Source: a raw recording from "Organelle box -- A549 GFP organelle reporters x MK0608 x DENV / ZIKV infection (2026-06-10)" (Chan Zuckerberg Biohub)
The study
Live A549 human lung adenocarcinoma cells, each well with one GFP organelle marker and one mCherry virus reporter, are imaged with or without dengue or Zika virus, and with MK-0608 (an inhibitor of viral genome replication) or DMSO. The collection allows organelles and reporter to be compared across these arms.

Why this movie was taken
It is one field of the uninfected, 30 µM MK-0608 arm (well 010), a control for the drug without virus. Top left: GFP-SEC61B (endoplasmic reticulum), maximum projection that may not span the whole cell depth. Top right: label-free phase, one plane. Bottom left: mCherry pAL40, a DENV infection sensor; from general knowledge, such sensors are anchored in the endoplasmic reticulum and move to the nucleus once cut by viral protease. Bottom right: merge, GFP green, mCherry magenta. Four frames at 0, 6, 12 and 18 h after the first frame; 0.352 µm per pixel; spinning-disk confocal. Time of drug addition is not given. Fluorescence has gamma 0.7 and fixed contrast; bright parts can saturate. Bleaching, drift and focus are uncorrected. Cells may move, divide or detach unseen between frames. Fields of one well may overlap and are not independent replicates.

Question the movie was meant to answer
In uninfected cells given MK-0608, what do the SEC61B marker, the sensor's distribution and the cells look like over 18 h, and does anything change?

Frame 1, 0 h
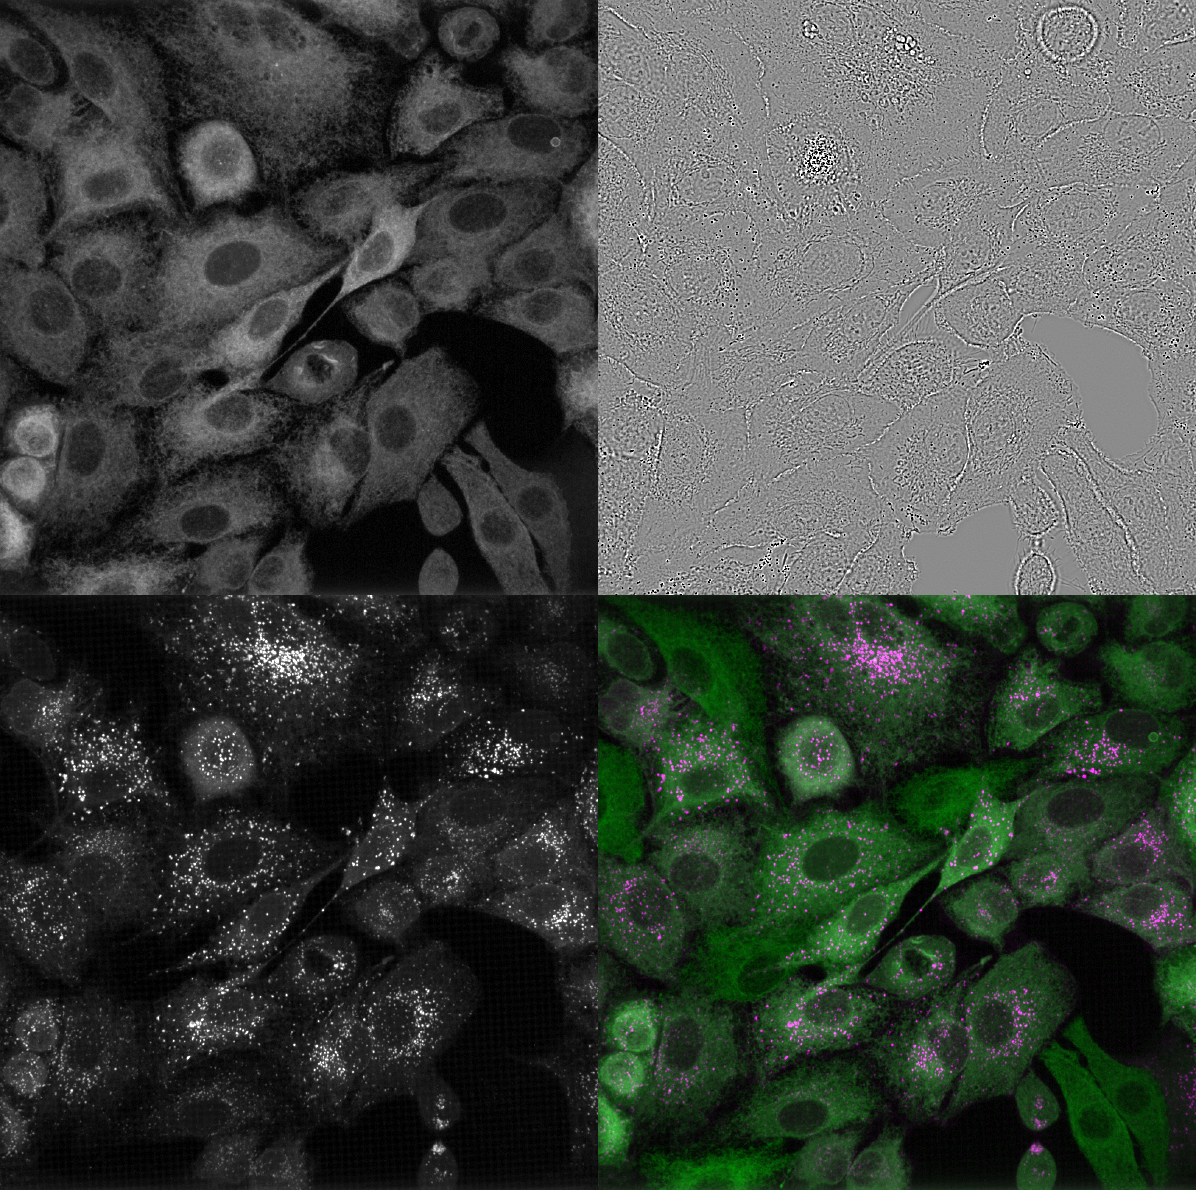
These A549 cells carry two reporters of the endoplasmic reticulum (ER). SEC61B is a tail-anchored subunit of the translocon, the channel through which new proteins enter the ER, so its GFP tag marks the ER and nuclear envelope. The sensor is expected to stay ER-anchored until dengue protease cuts it and sends mCherry to the nucleus, as in a published ER-anchored reporter of similar design [PMC9640912]. MK-0608, a nucleoside analogue, targets the viral polymerase; without virus, this arm tests whether drug, expression or time alone disturbs the cells.

At 0 h, most cells are spread and have intact-looking ER: SEC61B is dense around dark nuclei and thins into a lacy periphery. The population is cycling. Two cells joined by a narrow neck look to be in late cytokinesis, with sensor puncta crowded on both sides of the neck. Two rounded or partly rounded cells have SEC61B-rich sheets curving around a dark, irregular centre that excludes both reporters, so both are probably in mitosis.

Sensor nuclei are mostly dark, so there is no sign of cleavage. Yet much of the sensor sits in bright puncta, often clustered beside the nucleus, over a weak diffuse or reticular signal. These may be lysosomes, where mCherry keeps its fluorescence [PMC3931630], or aggregates; no marker here distinguishes them. Several SEC61B-positive cells show almost no sensor, so its expression is uneven and those cells could not report protease activity.

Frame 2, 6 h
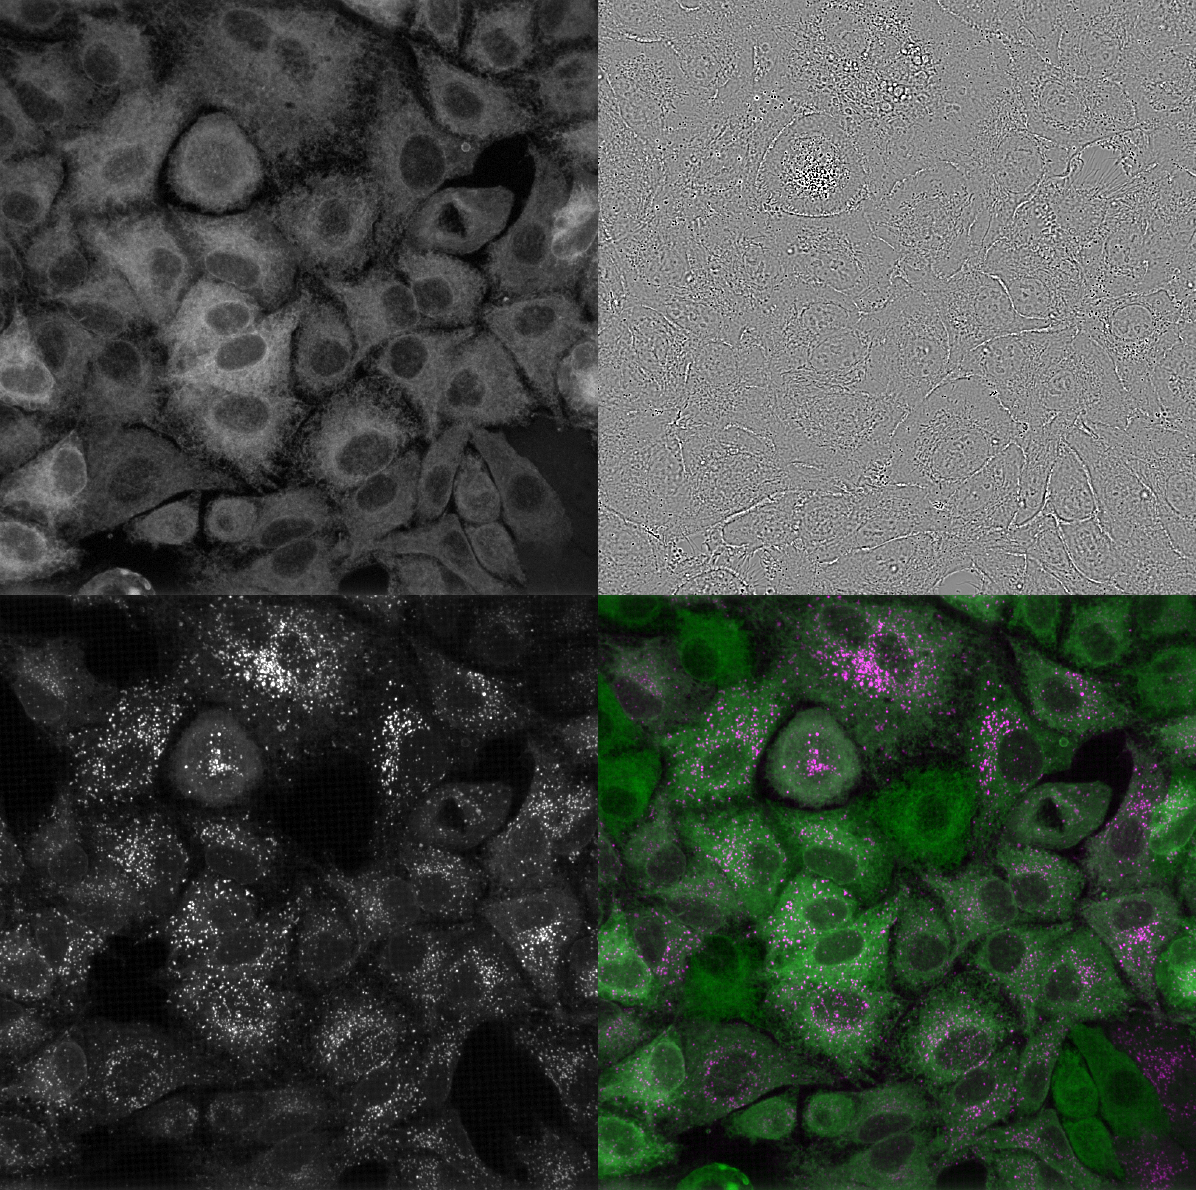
Over these 6 h the population has kept moving and dividing under MK-0608. Cells have spread or migrated into most of the cell-free space, which falls from about 9% to 2% of the field, and visible nuclei rise from about 40 to the mid-50s, though migration into the field also contributes. Cells lacking sensor act as natural lineage tags: near the lower margin, two large sensor-free cells have become three, because one has been replaced by two small adjoining cells with weakly outlined nuclei, almost certainly its daughters. Another cell, whose SEC61B and sensor are both excluded from an angular central zone, looks mitotic. At this interval I cannot follow the earlier mitotic cells or the cytokinesis pair with confidence.

SEC61B still marks nuclear envelopes and lacy peripheral ER, without widespread collapse or vesiculation. Sensor nuclei remain mostly dark and the puncta persist, consistent with no protease activity and a stable sensor compartment rather than a response developing with time.

One rounded, granular cell is still domed after 6 h, now wider (about 35 µm, from 30) and with its puncta drawn toward its centre. At 0 h its SEC61B outlined a round nucleus, and it never shows the sharply excluded centre of the mitotic cells, so it is more likely a poorly spread or stressed interphase cell than one held in mitosis. A large vacuolated cell also persists, apparently with two nuclei. Both looked unusual at 0 h, so neither clearly shows a new drug effect.

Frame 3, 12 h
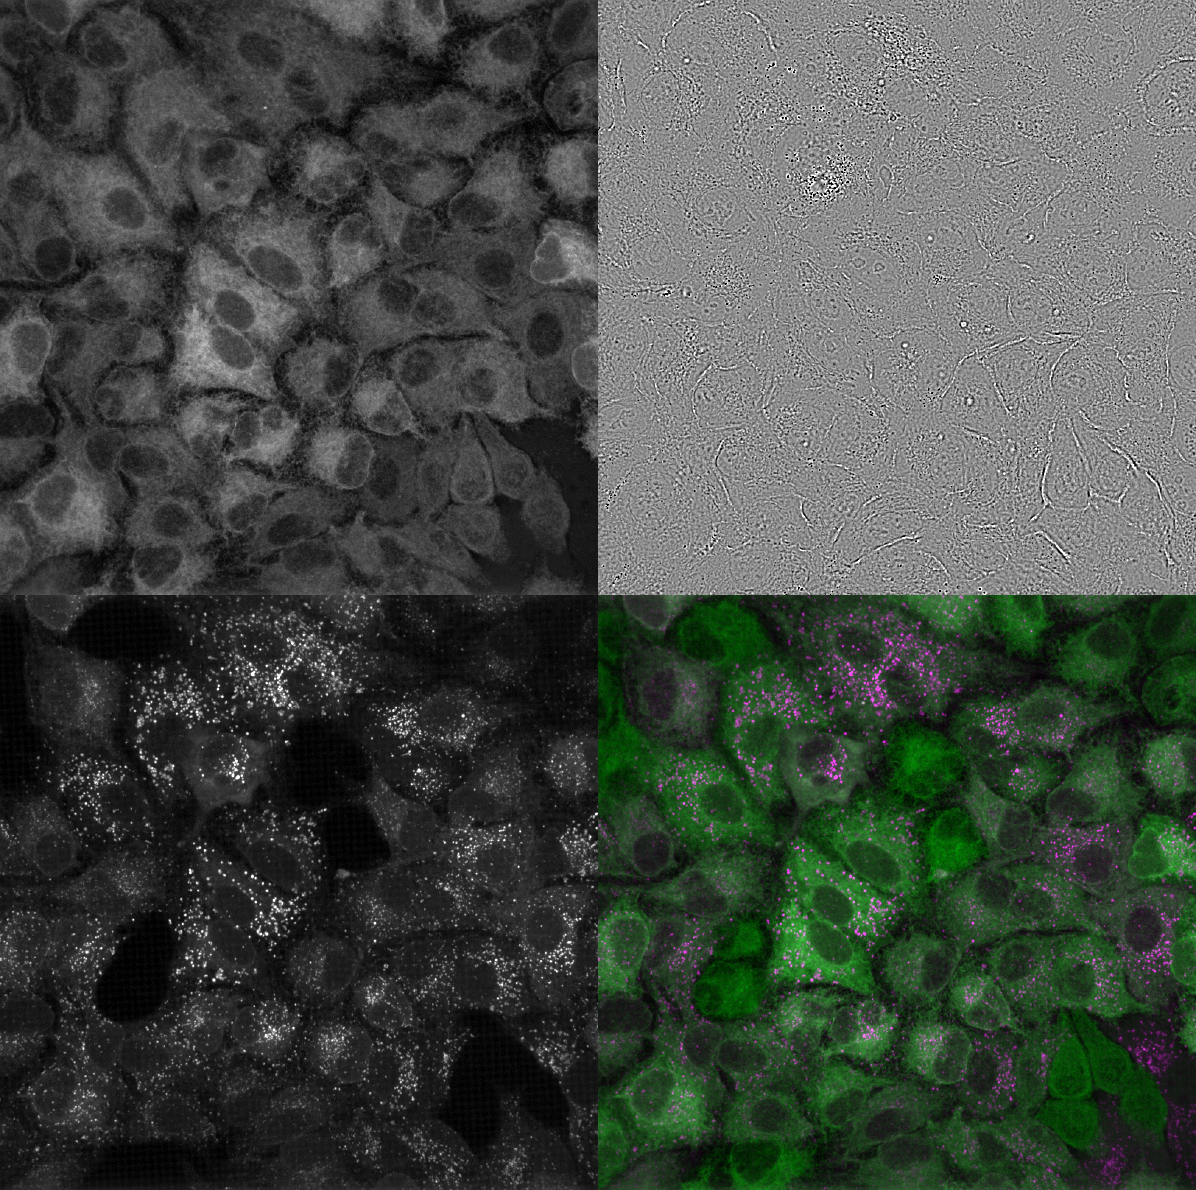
The population has continued to divide under MK-0608, now mostly by packing more cells into a nearly closed layer. Sensor-free cells show this best: at three separate sites a sensor-free cell present at 6 h has been replaced by two smaller ones, and the group at the lower margin now numbers four. Visible nuclei rise from the mid-50s to about 65, much as in the previous interval, so divisions are ongoing rather than a single burst. A cell at the edge of the field is rounded, with SEC61B sheets around a dark irregular centre, and looks mitotic now. Several sensor-positive neighbours are also small and often paired, with dense SEC61B beside indented or lobed nuclei, as in recently divided cells whose nuclei and ER are still rearranging. Crowding could also deform nuclei.

The long-rounded cell has apparently flattened in place, still carrying its granules and clustered puncta. SEC61B now outlines an irregular nucleus with a smaller dark body beside it, which could be a micronucleus or a vacuole among the granules. Since this cell lacked a mitotic ER pattern while round, respreading after poor attachment or stress is likelier than leaving mitosis without dividing, although its mitosis could have been missed between frames. It was already abnormal at 0 h, so the drug need not be the cause.

The cells have closed the upper gap. ER stays lacy and sensor nuclei mostly dark, so mixing of ER and nuclear contents at division has left no lasting nuclear sensor.

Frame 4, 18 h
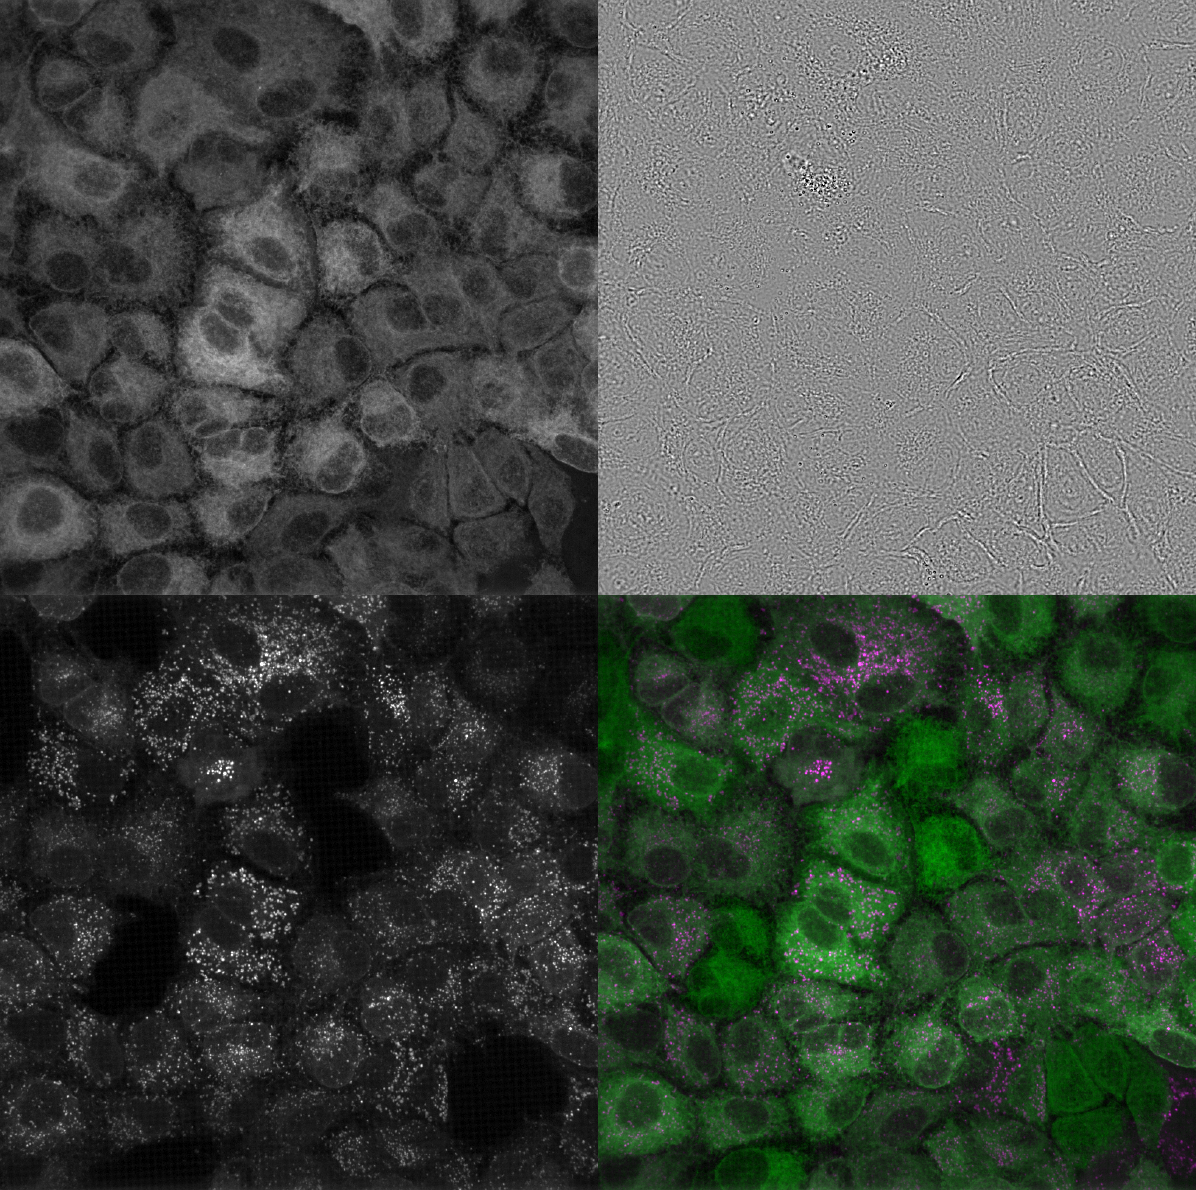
Over the last 6 h the cells have packed into a tighter sheet under MK-0608, with few new divisions evident. Near the upper left edge, two small adjoining cells sit where one sensor-positive cell was at 12 h, and the upper right holds more small cells, though migration may contribute. Visible nuclei rise only from about 65 to 69, a smaller gain than in either earlier interval, perhaps because the layer is now full. The sensor-negative pairs inferred as daughters remain, and the four sensor-free cells at the lower margin now meet along straight borders, suggesting crowding and firmer contacts.

The formerly rounded cell has stayed flat, with a lobed nucleus, and its puncta have gathered into one tight cluster beside it. This would suit organelles carried inward along interphase microtubules. The large vacuolated cell still has two nuclei, now well separated.

SEC61B still traces envelopes and lacy ER, and sensor nuclei stay mostly dark. The brightest puncta are about a fifth dimmer while their number hardly changes; dilution by division, turnover, bleaching or focus could explain that, and puncta also dim over the series in two vehicle-treated fields, so it is not specific to the drug. The field shows no general ER disruption or false sensor activation over 18 h, though one field cannot exclude subtler drug effects.

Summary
GFP-SEC61B, part of the translocon, marks the ER and nuclear envelope of these A549 cells. The mCherry sensor should stay ER-anchored until dengue protease releases it to the nucleus; without virus, it should remain outside.

At 0 h the cells were mostly spread around open gaps, with lacy ER and mostly dark sensor nuclei. One pair appeared to be in late cytokinesis and two cells in mitosis. By 6 h the cells had covered most of the free space (about 9% to 2% of the field), a mitotic-looking cell was present, and one sensor-negative cell had become a small pair. By 12 h three sites that had each held one sensor-negative cell held two, almost certainly daughters, another mitotic-looking cell was present, and many neighbours were small or had indented nuclei. By 18 h the cells formed a tighter sheet. Visible nuclei rose from about 40 to 54, 65 and 69, through division and probably migration, with the smallest gain last.

One cell that was round at 0 and 6 h was flat by 12 h, and its puncta were tightly gathered by 18 h. ER organization and sensor exclusion from nuclei persisted in most cells throughout.

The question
The movie answers this partly. All four frames show SEC61B in nuclear envelopes and lacy ER, and sensor in cytoplasmic puncta over a weak diffuse or reticular signal; measurable nuclei typically carry about 0.6 of the surrounding sensor signal at every time. A dengue-infected vehicle field of the same dataset shows what this field lacks: bright sensor nuclei from 6 h and dense SEC61B masses beside nuclei by 12 h. I see no general ER collapse, widespread cell loss or false sensor activation. What changes is the population: gaps close, mainly from 0 to 6 h, cells divide, and crowding follows. The brightest puncta dim by roughly a third over 18 h, but they dim by a fifth to under a third in two uninfected vehicle fields, so this needs no drug effect; bleaching or turnover could contribute. Those vehicle fields also show mitoses, gap closure, lobed nuclei and sensor puncta. With one main field and unknown drug timing, this still cannot show that MK-0608 has no effect.

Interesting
1. The sensor is mostly punctate rather than evenly reticular. A cell beside the sensor-free group has puncta but almost no detectable SEC61B, so abundant GFP-SEC61B seems unnecessary for them, and vehicle-treated cells have them too, so the drug is not required. They could be lysosomes retaining mCherry, or aggregates. I am confident of the pattern, not its identity. LysoTracker, LAMP1 staining and a bafilomycin test of turnover would help.

2. The long-rounded cell flattened without a visible partner and had a small dark body beside its nucleus at 12 h. While round it showed a nucleus-like centre at 0 h and never the excluded centre of the mitotic cells, so respreading is likelier than mitotic slippage, with moderate confidence. Imaging every 5 to 10 min with a DNA and tubulin label, in drug and DMSO, would decide.

3. Some cells have lobed nuclei, and the large vacuolated cell has two, which may reflect failed cytokinesis; similar cells occur in vehicle fields. A bright SEC61B region also keeps two close nuclei from 6 to 18 h. Two separate SEC61B-rich cells stood nearby at 0 h, so it may instead be two neighbours pressed together, though I cannot trace them across 6 h. Membrane and DNA labels, scored in both arms, would test this and whether MK-0608 matters.

